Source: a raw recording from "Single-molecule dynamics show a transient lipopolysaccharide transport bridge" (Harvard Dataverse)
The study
The authors follow single dye-labelled subunits (LptA, B, C, D or E) of the machine that carries lipopolysaccharide from the inner to the outer membrane, in bacteria inferred to be live Escherichia coli. Some strains also carry arabinose-inducible proteins.

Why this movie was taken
It is one of many recordings made to track labelled subunits under different conditions. Here LptC, the inner-membrane-anchored subunit, is labelled (tag and dye unknown). Cells carry arabinose-inducible extra wild-type LptC; this is the control without arabinose. Yellow to white: LptC, by TIRF, which lights only the cell side next to the coverslip. Blue: cell bodies from one inverted phase-contrast still taken about 22 s earlier and repeated in every frame, so it cannot show change and may be offset. 150 frames, 0.10 s apart, 0 to 15.2 s of a 51 s recording; no stimulus. Spot-rich 30.7 µm crop, 0.080 µm per pixel, smoothed, background subtracted, fixed contrast, no bleach or drift correction. Spots can vanish by bleaching, blinking or leaving the lit zone; some may be dye on the glass. Brightness and spot counts cannot be compared between movies.

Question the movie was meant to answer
How do single LptC molecules behave over time when extra LptC is not induced?

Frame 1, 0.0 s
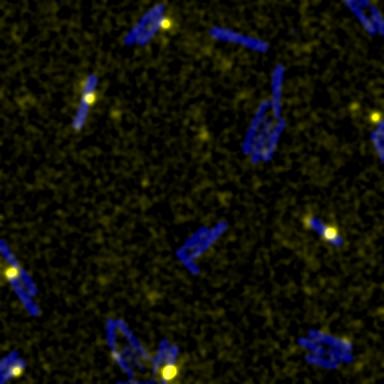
LptC is one part of the bridge that carries lipopolysaccharide out of the bacterium. In E. coli, other work shows that the ATPase LptB powers LptF and LptG, which pull lipopolysaccharide from the inner membrane. It then passes through LptC's periplasmic domain, along LptA, and out through LptD-LptE in the outer membrane. LptC's single transmembrane helix packs against LptF-LptG.

Motion can therefore hint at LptC's partners. An LptC joined through LptA to the slow-moving outer-membrane complex should be nearly fixed, whereas one free in the inner membrane, or only on LptB2FG, should diffuse more. Extra LptC would compete for these sites; without arabinose, that competition should be small.

Labelled LptC is sparse now: about seven bright, compact spots lie on or beside rods, while many cells have none. One sits partway along a lone rod, and another on a short cell that also has a fainter spot at its pole. Their compactness suggests little movement during the exposure, but one frame cannot establish binding. The largest spot, in the lower cluster, may contain several dyes. Two spots just beyond cell ends could be membrane LptC displaced by overlay offset, or dye on the glass. Faint haze over some cells could be fast-moving or out-of-focus LptC, or autofluorescence.

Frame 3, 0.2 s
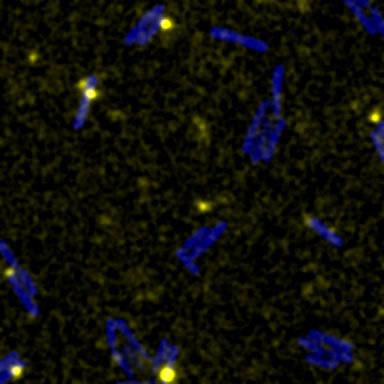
LptC already shows two behaviours, mobile and nearly fixed. On the lone rod, the bright LptC moves about 0.4 µm toward one pole in two similar steps, while several other spots hold their positions, so stage drift cannot explain it. This would fit diffusion of LptC, alone or on LptB2FG, in the inner membrane; two steps cannot show directed transport or identify its partners. The large spot in the lower cluster also shifts by about 0.3 µm, but if it holds several dyes, unequal flicker could move its centre.

The spots beside the upper cluster, near the right-hand cell and in the lower-left cell stay put, as bridge-bound LptC should, though dye on glass would too.

The short cell's bright LptC stays nearly still, then vanishes within one frame, probably from one dye bleaching or blinking rather than loss of protein. A bright spot that appeared between cells and is now dimming is probably stray dye on glass.

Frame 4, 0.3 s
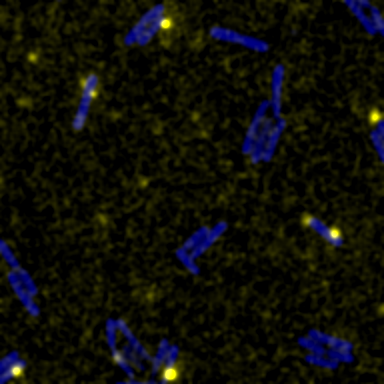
The short cell shows a bright LptC again, near its far end where the earlier one went dark. Bleaching is permanent, so if this is the same molecule, my earlier reading should shift to blinking: the dye went dark while LptC stayed in the membrane. Another LptC diffusing in from the unlit side of the cell could look the same. The spot at the opposite pole also brightens, perhaps by flicker or by moving deeper into the lit zone.

On the lone rod, the mobile LptC drops to a faint remnant near its last position. It probably blinked or bleached partway through the exposure, or moved around the cell's curve, so its track is interrupted. The spot on the left-edge cell also disappears, as does the probable glass-bound dye.

The lower-cluster spot shifts again, by about 0.3 µm, while three other bright spots hold still. That strengthens the case for local mobility, although flicker among several dyes remains possible.

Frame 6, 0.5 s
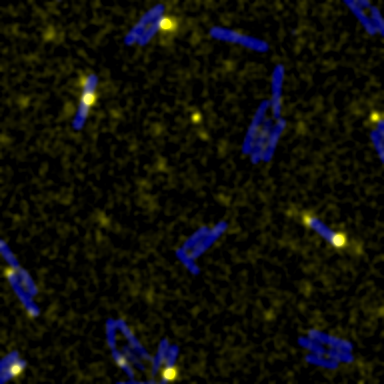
LptC on the lone rod is still mobile. The faint remnant regains its brightness and moves about 0.4 µm toward mid-cell in the last 0.1 s. If this is the same molecule, its dye had blinked or left the lit zone rather than bleached. A second LptC arriving from the unlit side remains possible.

On the short cell, LptC jumps about 0.5 µm to the nearby pole and brightens, then barely moves in the next frame. It may be diffusing into the end of the membrane and lingering there, since the curved cap limits how far it can go. Two frames cannot distinguish that from capture by a bridge, and the added brightness could mean a second dye.

The upper-cluster and lower-left LptC spots remain nearly fixed. The large lower-cluster spot dims and recovers but moves only 0.1–0.2 µm, about what flicker could produce, so its case for mobility weakens. A faint spot also appears on the left-edge cell, perhaps LptC reappearing after its earlier loss.

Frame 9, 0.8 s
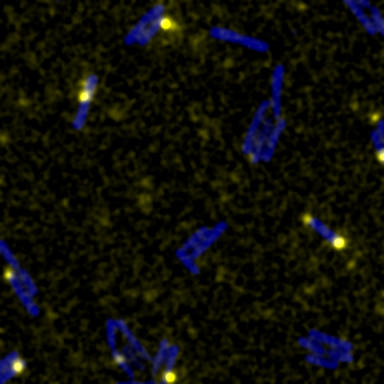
LptC's mobility now varies over time within single tracks. On the lone rod, the molecule that had jumped about 0.4 µm in one frame takes 0.3 s to cover a similar distance, in steps of under 0.2 µm. It may have joined a slower assembly, but uneven random steps, or movement around the cell's curve that TIRF flattens, could look the same.

Correcting my earlier reading, the lower-left LptC is not simply fixed: it shifts about 0.4 µm. The lower-cluster spot creeps about 0.3 µm in a different direction while the upper-cluster spot holds still, which argues against drift.

The short cell's LptC stays within about 0.25 µm of its pole. This longer dwell fits bridge capture or confinement by the cap. On the left-edge cell, LptC brightens and then dims nearly in place, favouring a blinking dye on slow LptC. A new spot appears on the right-hand cell while its neighbour persists, so it is probably another LptC.

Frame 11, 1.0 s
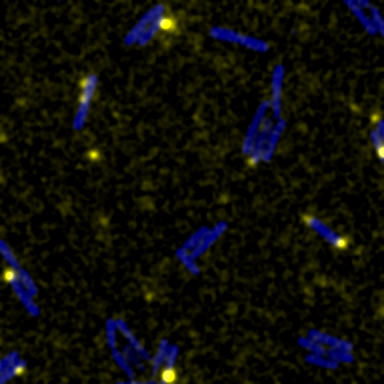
LptC on the lone rod now looks like at least two molecules. The bright one holds its place until 0.9 s, then drops to a faint spot almost where it was, while a second faint spot persists about 1.2 µm nearer the pole, where a weak shoulder was already visible. One LptC racing between the two sites is therefore less likely, and earlier jumps on this cell may partly reflect one dye fading as another brightened.

LptC in the lower-left cell creeps another 0.4 µm while dimming. On the right-hand cell the two signals differ: the one that appeared at 0.8 s shifts about 0.4 µm along the cell, while the older one at the cell's end stays within 0.1 µm, as bridge-bound LptC or dye on glass would. The left-edge, upper-cluster and lower-cluster spots move 0.2 µm or less.

The short cell's polar LptC dims but stays within 0.2 µm, extending a dwell that still fits either bridge binding or confinement by the cap. A new spot lies about 2.5 µm beyond the lone rod, too far for overlay offset to be likely, so it is probably dye on glass.

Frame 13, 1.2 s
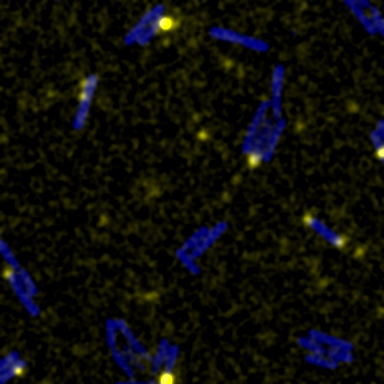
LptC on the lone rod occupies the same two sites about 1 µm apart, supporting two slow molecules over one shuttling. The site nearer mid-cell flares for one frame and dims in place, so dye flicker or movement in depth explains that change better than travel along the membrane.

At the lower end of the right-of-centre cluster, LptC brightens over 0.2 s within about 0.2 µm. It probably recovered from a dim state or moved deeper into the lit zone; a second LptC arriving is also possible. The left-edge LptC drops sharply but leaves a faint spot in place. On the right-hand cell, the older signal at the cell's end fades out without moving, probably by dye loss, while the newer LptC stays bright and nearly still.

Lower-left LptC stops creeping, and the short cell's LptC dims but remains at its pole. The lower-cluster spot shifts about 0.3 µm while upper-cluster LptC holds still, so local movement remains plausible there. The probable glass-bound dye below the lone rod vanishes in one frame, as a single bleaching or blinking dye would.

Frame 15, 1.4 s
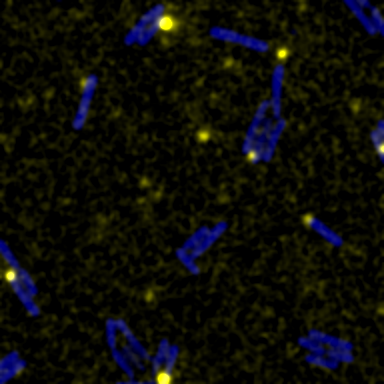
Several LptC signals end in place rather than moving away, so dye loss is now shortening the tracks. The lone rod's site nearer mid-cell and one of the short cell's two polar spots go dark within one frame. Lower-left LptC fades at 1.3 s and is gone by 1.4 s. Bleaching or blinking is the likeliest cause, though exit from the lit zone remains possible. The lone rod's poleward LptC persists, supporting two molecules there.

At the lower end of the right-of-centre cluster, LptC steps about 0.3 µm inward, then barely moves. The right-hand cell's LptC shifts about 0.4 µm, while upper-cluster LptC stays put, so the motion is local. A single step and pause cannot show capture by a bridge.

Left-edge LptC recovers strongly within about 0.2 µm, again favouring a blinking dye on slow protein. A bright spot appears about 1 µm beyond a rod tip, probably dye on glass, unless that cell has shifted since the still.

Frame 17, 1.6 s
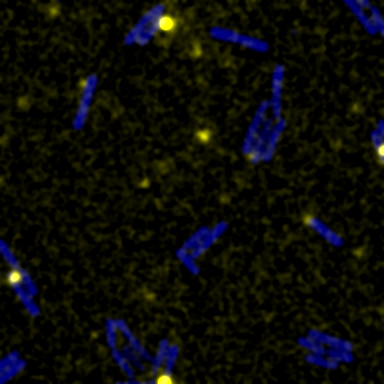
LptC on the left-edge cell now moves as well as flickers: it stays bright and shifts about 0.4 µm obliquely across the cell in two similar steps. The upper-cluster LptC and an isolated, probably glass-bound spot between cells hold still, so drift is unlikely. This fits LptC diffusing in the inner membrane, alone or on LptB2FG. Two steps cannot identify its partners, and a nearby second dye could also pull the spot's centre. My earlier "slow protein" label for this molecule was too general.

At the lower end of the right-of-centre cluster, LptC holds its place, then dims to a faint remnant at 1.6 s. That favours blinking, partial dye loss or movement in depth over travel along the membrane. On the short cell, the LptC that had moved to one pole has not returned. Only the dimmer signal at the opposite pole remains, in the place it has held since the start; bridge binding, confinement by that cap and stuck dye all fit it.

The probable glass-bound dye beyond the rod tip vanishes in one frame, and lower-left LptC has not returned, which slightly favours bleaching or a long dark state.

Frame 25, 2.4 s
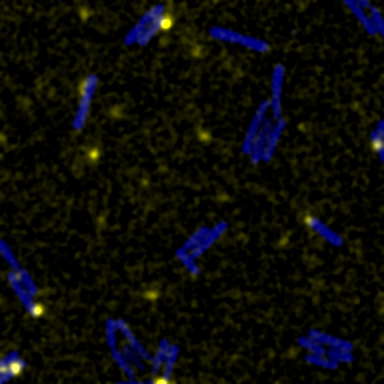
LptC keeps both behaviours, but more of its comings and goings now look like dye switching. On the left-edge cell, LptC creeps about 0.7 µm along the rod by 2.1 s while dimming, then largely disappears. The spot that brightens at that cell's pole is probably another LptC, because a faint one was already there at 1.9 s while the first was still visible.

The right-hand cell's LptC vanishes at 1.9 s and returns in the same place, as a blinking dye would, though a brief excursion past the crop edge is possible. It then shifts about 0.6 µm. Upper-cluster LptC holds still, while a second spot 1 µm away lasts only about 0.3 s.

LptC reappears in the lower-left cells at 2.0 s, with two spots by 2.4 s. This weakens my bleaching reading, although they could be new molecules. The dim signal left at the short cell's opposite pole stays put, so bridge binding, cap confinement and stuck dye remain unresolved.

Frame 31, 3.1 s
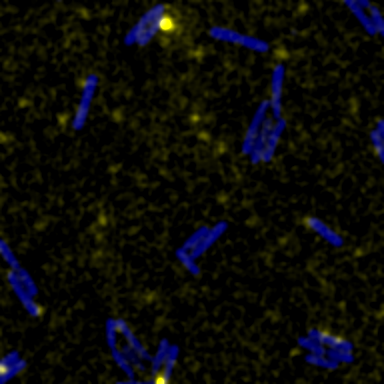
Most of the LptC signal lost over this interval disappears without visible travel, so dye loss or switching dominates over diffusion. Left-edge polar LptC falls sharply by 2.6 s and is nearly absent until a faint spot returns at the same pole at 3.1 s. This favours blinking on slow LptC, though another molecule could have arrived. Lower-left LptC fades one spot at a time, then one spot partly recovers at the crop edge. Right-hand LptC flickers too weakly to track.

Upper-cluster LptC is the steadiest, staying within about 0.1 µm. That fits bridge binding, but an immobile dye on the glass at the cell's edge would look the same. The short cell's polar LptC dims in place, still ambiguous between binding and cap confinement.

On the lower-right cluster, an LptC spot appears at 3.0 s and is joined by another about 1.3 µm away. The bright spot just outside this cluster is still visible at 3.0 s, so the first arrival is not that molecule jumping. The outside spot stays put and vanishes in one frame, probably dye on glass.

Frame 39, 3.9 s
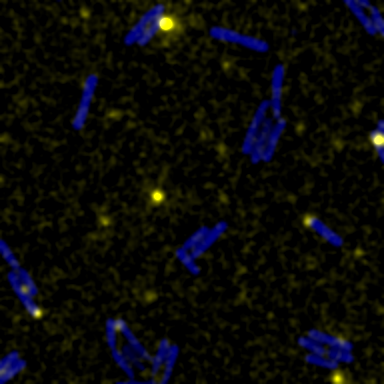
LptC at several sites returns or brightens without travelling, so dye switching on slow protein still explains most changes. At the left-edge pole, LptC recovers at 3.2 s, peaks at 3.5 s, dips and brightens again, all within about 0.2 µm. At 3.9 s a fainter spot appears about 2 µm away on the same group of cells while the polar one remains, so it is another LptC. The right-hand cell's LptC brightens sharply at 3.6 s and then barely moves. Upper-cluster LptC stays fixed, and the short cell's LptC brightens modestly at its pole; neither change separates bridge binding from dye on glass or cap confinement.

The lower cluster's bright LptC is lost between 3.6 and 3.8 s. It had shifted toward the crop edge, so exit from view competes with bleaching. Lower-left LptC briefly shows two spots 1.7 µm apart, then fades.

The spot appearing between cells at 3.9 s is probably dye on glass. The one just beyond the lower-right cluster returns at 3.8 s to the place, within 0.1 µm, where a spot went dark about 0.7 s before. It is therefore probably one immobile, blinking dye rather than a new arrival.

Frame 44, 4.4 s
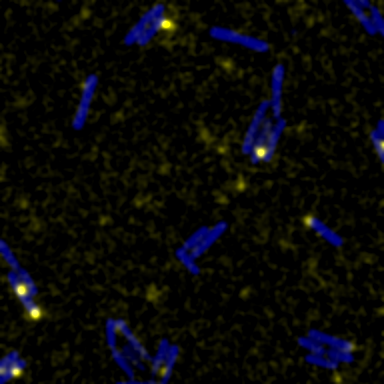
LptC on the left-edge cells now forms two separate slow signals: the polar spot and the one about 2 µm away flicker independently and each shifts only about 0.3 µm or less. The second is lost at 4.0 s, returns faintly and is bright by 4.4 s, so dye switching or movement in depth fits better than exchange between the sites.

Upper-cluster LptC drops sharply at 4.1 s and stays dimmer in place for the next 0.3 s. Several dyes with one gone dark would explain a partial drop, but so brief a dip cannot tell blinking from bleaching; binding versus glass remains open.

Elsewhere LptC moves. The right-hand molecule shifts about 0.6 µm, mostly within 0.1 s, and the crop edge cuts off some of its signal. Lower-left LptC reappears and creeps about 0.5 µm in 0.4 s, consistent with slow diffusion.

LptC appears abruptly at 4.4 s at the lower end of the right-of-centre cluster, near the site lost earlier, perhaps an old dye recovering or a new arrival.

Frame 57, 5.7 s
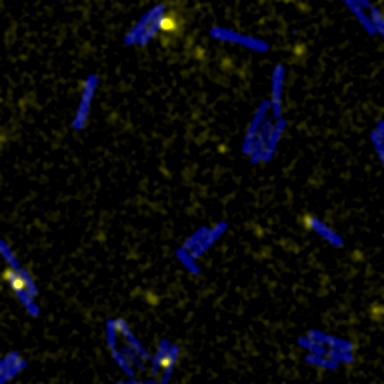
LptC shows slow movement, pauses and abrupt dye loss. On the left-edge cells, the LptC away from the pole creeps about 0.8 µm by 5.3 s, dimming and recovering on the way, then shifts back slightly. That reversal fits diffusion in the inner membrane better than transport. The polar LptC stays put until 5.1 s and is gone by 5.3 s, probably by bleaching or blinking. A faint spot 1 µm from the mobile one at 5.7 s is probably another LptC.

At the lower end of the right-of-centre cluster, LptC brightens and creeps about 0.7 µm by 4.8 s, then vanishes by 5.1 s. Right-hand and lower-left LptC also disappear. In the lower cluster, LptC brightens, shifts about 0.5 µm, then lingers within 0.2 µm from 5.1 s, too briefly to show bridge capture.

Upper-cluster LptC regains its brightness by 4.6 s without moving, so its recent dimming was more likely blinking than permanent loss of one dye. Bridge binding versus glass stays unresolved.

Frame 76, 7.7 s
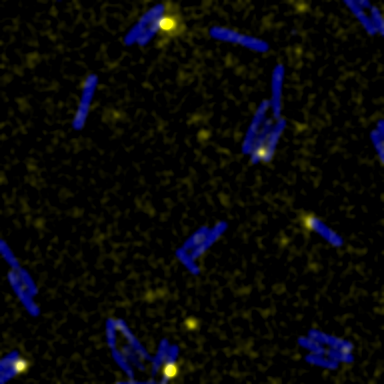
LptC is still creeping slowly in the membrane while its dyes switch on and off. The lower-cluster LptC dims in place, is bright again by 6.7 s, then drifts about 0.7 µm toward the crop edge by 7.7 s. Its earlier lingering was therefore a pause, not evidence of lasting bridge capture, unless a second molecule took over while it was dim.

Lower-left LptC is visible at 6.0 s, dark at 6.3 s and back in nearly the same place at 6.7 s, as blinking on slow protein would look. It then shifts about 0.5 µm. Left-edge LptC moves another 0.4 µm along the cell, dims at 6.7 s and is lost by 7.3 s; its faint neighbour is already gone by 6.0 s.

LptC reappears at the lower end of the right-of-centre cluster at 6.8–7.0 s, then dims and creeps about 0.6 µm inward by 7.7 s in small successive steps, as slow diffusion would look. The short cell's polar LptC and the upper-cluster spot hold still. The latter's sustained brightness makes several emitters, perhaps an aggregate, more likely than one LptC.

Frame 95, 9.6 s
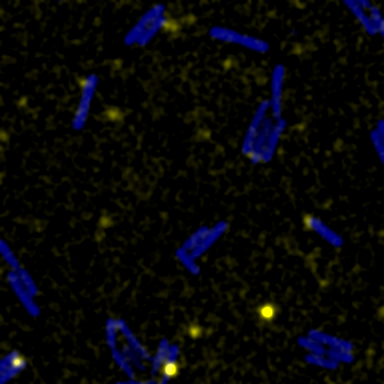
Upper-cluster LptC loses most of its signal in place: it falls over about 0.6 s from 7.7 s, is faint by 9.0 s, then brightens briefly at 9.3–9.4 s before fading again. The remaining glow is split between the original site and a dimmer patch about 0.5 µm farther from the cell. Several dyes at two neighbouring sites, darkening and partly recovering, fit this better than one LptC; movement in depth remains possible, and membrane versus glass is still open.

At the lower end of the right-of-centre cluster, LptC brightens, shifts about 0.5 µm, is dark at 8.6 s, recovers nearby by 9.3 s and is nearly dark again. Blinking on slow LptC explains this best, though a second molecule could have taken over. Lower-left LptC is similarly lost at 9.0 s and back within about 0.4 µm by 9.6 s. Left-edge LptC reappears, then fades.

Lower-cluster LptC stays bright with no net shift, so its outward creep did not continue. The short cell's polar LptC persists, dimmer. Bright isolated spots at 8.6 and 9.6 s are probably dye on glass.

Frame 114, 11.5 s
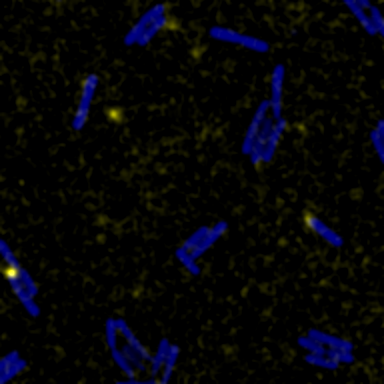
LptC signal now ends both by abrupt dye loss and by movement. The bright lower-cluster LptC is at full strength at 9.6 s, dimmer for a single frame and gone by 9.9 s, with no return. It sat over 1 µm from the crop edge and had been creeping slowly, so bleaching or a long dark state is likelier than exit. The one dimmer frame could be a dye failing partway through an exposure or the last of two dyes, so the number of dyes stays open.

Lower-left LptC flickers while staying within about 0.4 µm until 10.6 s, then travels. From 10.9 to 11.2 s it crosses roughly 1.4 µm in growing steps while fading, and is last seen at the crop edge. Here the loss is better explained by fast LptC diffusing out of view than by blinking. If this is one molecule, it switched from slow to fast, as LptC released from a slower assembly would, though free diffusion also takes uneven steps.

On the left-edge cells, LptC is faint at 11.2 s and bright by 11.5 s in almost the same place. An old dye may have recovered, or LptC may have arrived from the unlit side. The central cluster's brief spot is too short-lived to interpret. The short cell's dim polar LptC and the upper-cluster remnant stay put. Two bright spots between cells vanish without moving, as dye on glass would.

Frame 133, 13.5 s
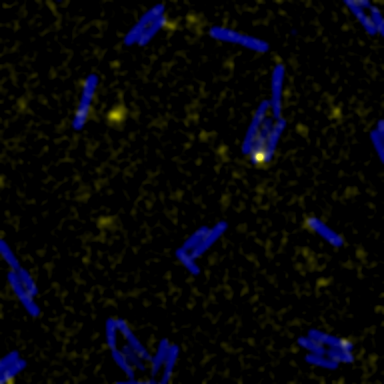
LptC at the lower end of the right-of-centre cluster shows a pause followed by movement. Bright by 12.1 s after being dark at 11.8 s, it stays within about 0.1 µm until 12.9 s, then moves about 0.6 µm inward by 13.5 s. The other bright sites are too dim or short-lived to rule out drift well, but the short cell's pole holds still. The pause could be temporary bridge association or slow diffusion; a second dye could also pull the spot's centre, since brightness jumps at 13.2 s.

Left-edge LptC dims and recovers nearly in place, shifts about 0.4 µm while fading at 12.9 s, and is gone by 13.2 s. Central-cluster LptC is fixed at 12.1–12.4 s, then lost, probably by dye switching or bleaching. LptC shows again at the lower-left crop edge from about 12.9 s, near where the moving one left view.

In the upper cluster, signal flares at 11.9–12.0 s and again at 12.8–12.9 s, about 0.4 µm from the dim remnant but at the site of the original bright spot. At least part of that spot's loss was therefore probably a reversible dark state rather than bleaching, though another LptC reaching the same site is possible. The short cell's polar LptC dims in place. The isolated 13.2 s spot is probably dye on glass.

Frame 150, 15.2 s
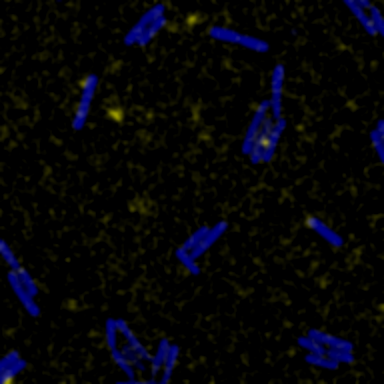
LptC at the lower end of the right-of-centre cluster goes dark by 13.8 s, and by 14.3 s a dimmer LptC appears about 1.1 µm further in. It then stays within about 0.2 µm to 15.2 s. This is more probably a second LptC, or one recovering from a dark state, than the first molecule travelling unseen, though the dark gap leaves time for diffusion. Its steady second fits bridge association or slow diffusion.

The short cell's polar LptC persists, and lower-left LptC stays near the crop edge. A weak signal that comes and goes toward the lone rod's far end is too close to background to call LptC. Lower-right LptC fades in place, and the upper-cluster remnant becomes nearly undetectable, probably from dye loss. Spots between cells, including one seen beside the central cluster only at 14.9 s, are probably dye on glass.

Overall, uninduced cells show long-dwelling and creeping LptC, but dye switching breaks most tracks, so the bridge-bound fraction stays unknown.

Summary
LptC links the LptB2FG lipopolysaccharide extractor to the LptA bridge and the LptD-LptE complex in the outer membrane. Bridged LptC should barely move, while unbridged LptC should diffuse more. Here, sparse LptC shows long dwells, slow creeping and pauses. Left-edge LptC moves about 0.7 µm by 2.1 s. Lower-cluster LptC lingers around 5.1–6.7 s, then shifts by 7.7 s, and its signal is lost within about 0.2 s by 9.9 s. Lower-left LptC stays within about 0.4 µm, then crosses roughly 1.4 µm to the crop edge at 10.9–11.2 s. LptC in the right-of-centre cluster dwells at 12.1–12.9 s, then moves about 0.6 µm.

On the short cell, the LptC that moved to one pole disappears by 1.4 s. The lasting polar signal is a different spot at the opposite pole, present from 0.0 to 15.2 s. Many signals disappear and return nearly in place, probably because of dye blinking. The upper-cluster spot fades from 7.7 s, partly recovers at 9.3 s, and flares again at its original site near 12 and 12.9 s, so it probably held several dyes, at least one of them blinking.

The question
This movie answers the question partly. Without induction, LptC includes long-dwelling and locally mobile signals: compare the short cell's pole at 2.4, 7.7 and 15.2 s with the left-edge LptC at 1.4–2.1 s and the lower-left LptC at 10.9–11.2 s. Fixed spots hold their places within about 0.1 µm, arguing against drift. Some tracks pause and move, so a short dwell does not establish bridge binding. Blinking, spot overlap and glass-bound dye prevent a reliable bound fraction or dwell time, and fast LptC could blur into the background. Typical frame-to-frame steps in two induced recordings (about 0.10–0.11 µm) fall within the spread of three uninduced ones, this included (about 0.07–0.12 µm). Localisation error and stuck dye contribute to these steps, so this neither shows nor excludes an effect of extra LptC.

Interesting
1. LptC persists at one pole of the short cell for 15 s, flickering and becoming dimmer late on without a single clean loss, and a similar dim signal stays beside one pole of the lone rod. Bridges might be retained near the slow-moving polar outer membrane, but cap confinement or stuck dye could look the same. Confidence is low. Two-colour imaging with LptD, and an LptC mutant unable to bind LptA, would help.

2. LptC pauses, then moves, in the lower, lower-left and right-of-centre clusters; the lower-left run is the fastest. This could report bridges forming and breaking, or simply uneven diffusion. Confidence is moderate that the motion is real, low for exchange. Simultaneous LptA tracking with a less blinking dye, compared with simulated diffusion, could separate them.

3. Upper-cluster signal comes from two sites about 0.4–0.5 µm apart, and the brighter one fades, then flares again in place. Several LptC molecules may cluster, perhaps at neighbouring bridges or in an aggregate, or dyes may be stuck to the glass there. Confidence is moderate for several dyes, low for a biological cluster. Photobleaching-step counts, a fresh cell outline and cell-free dye controls would test it.

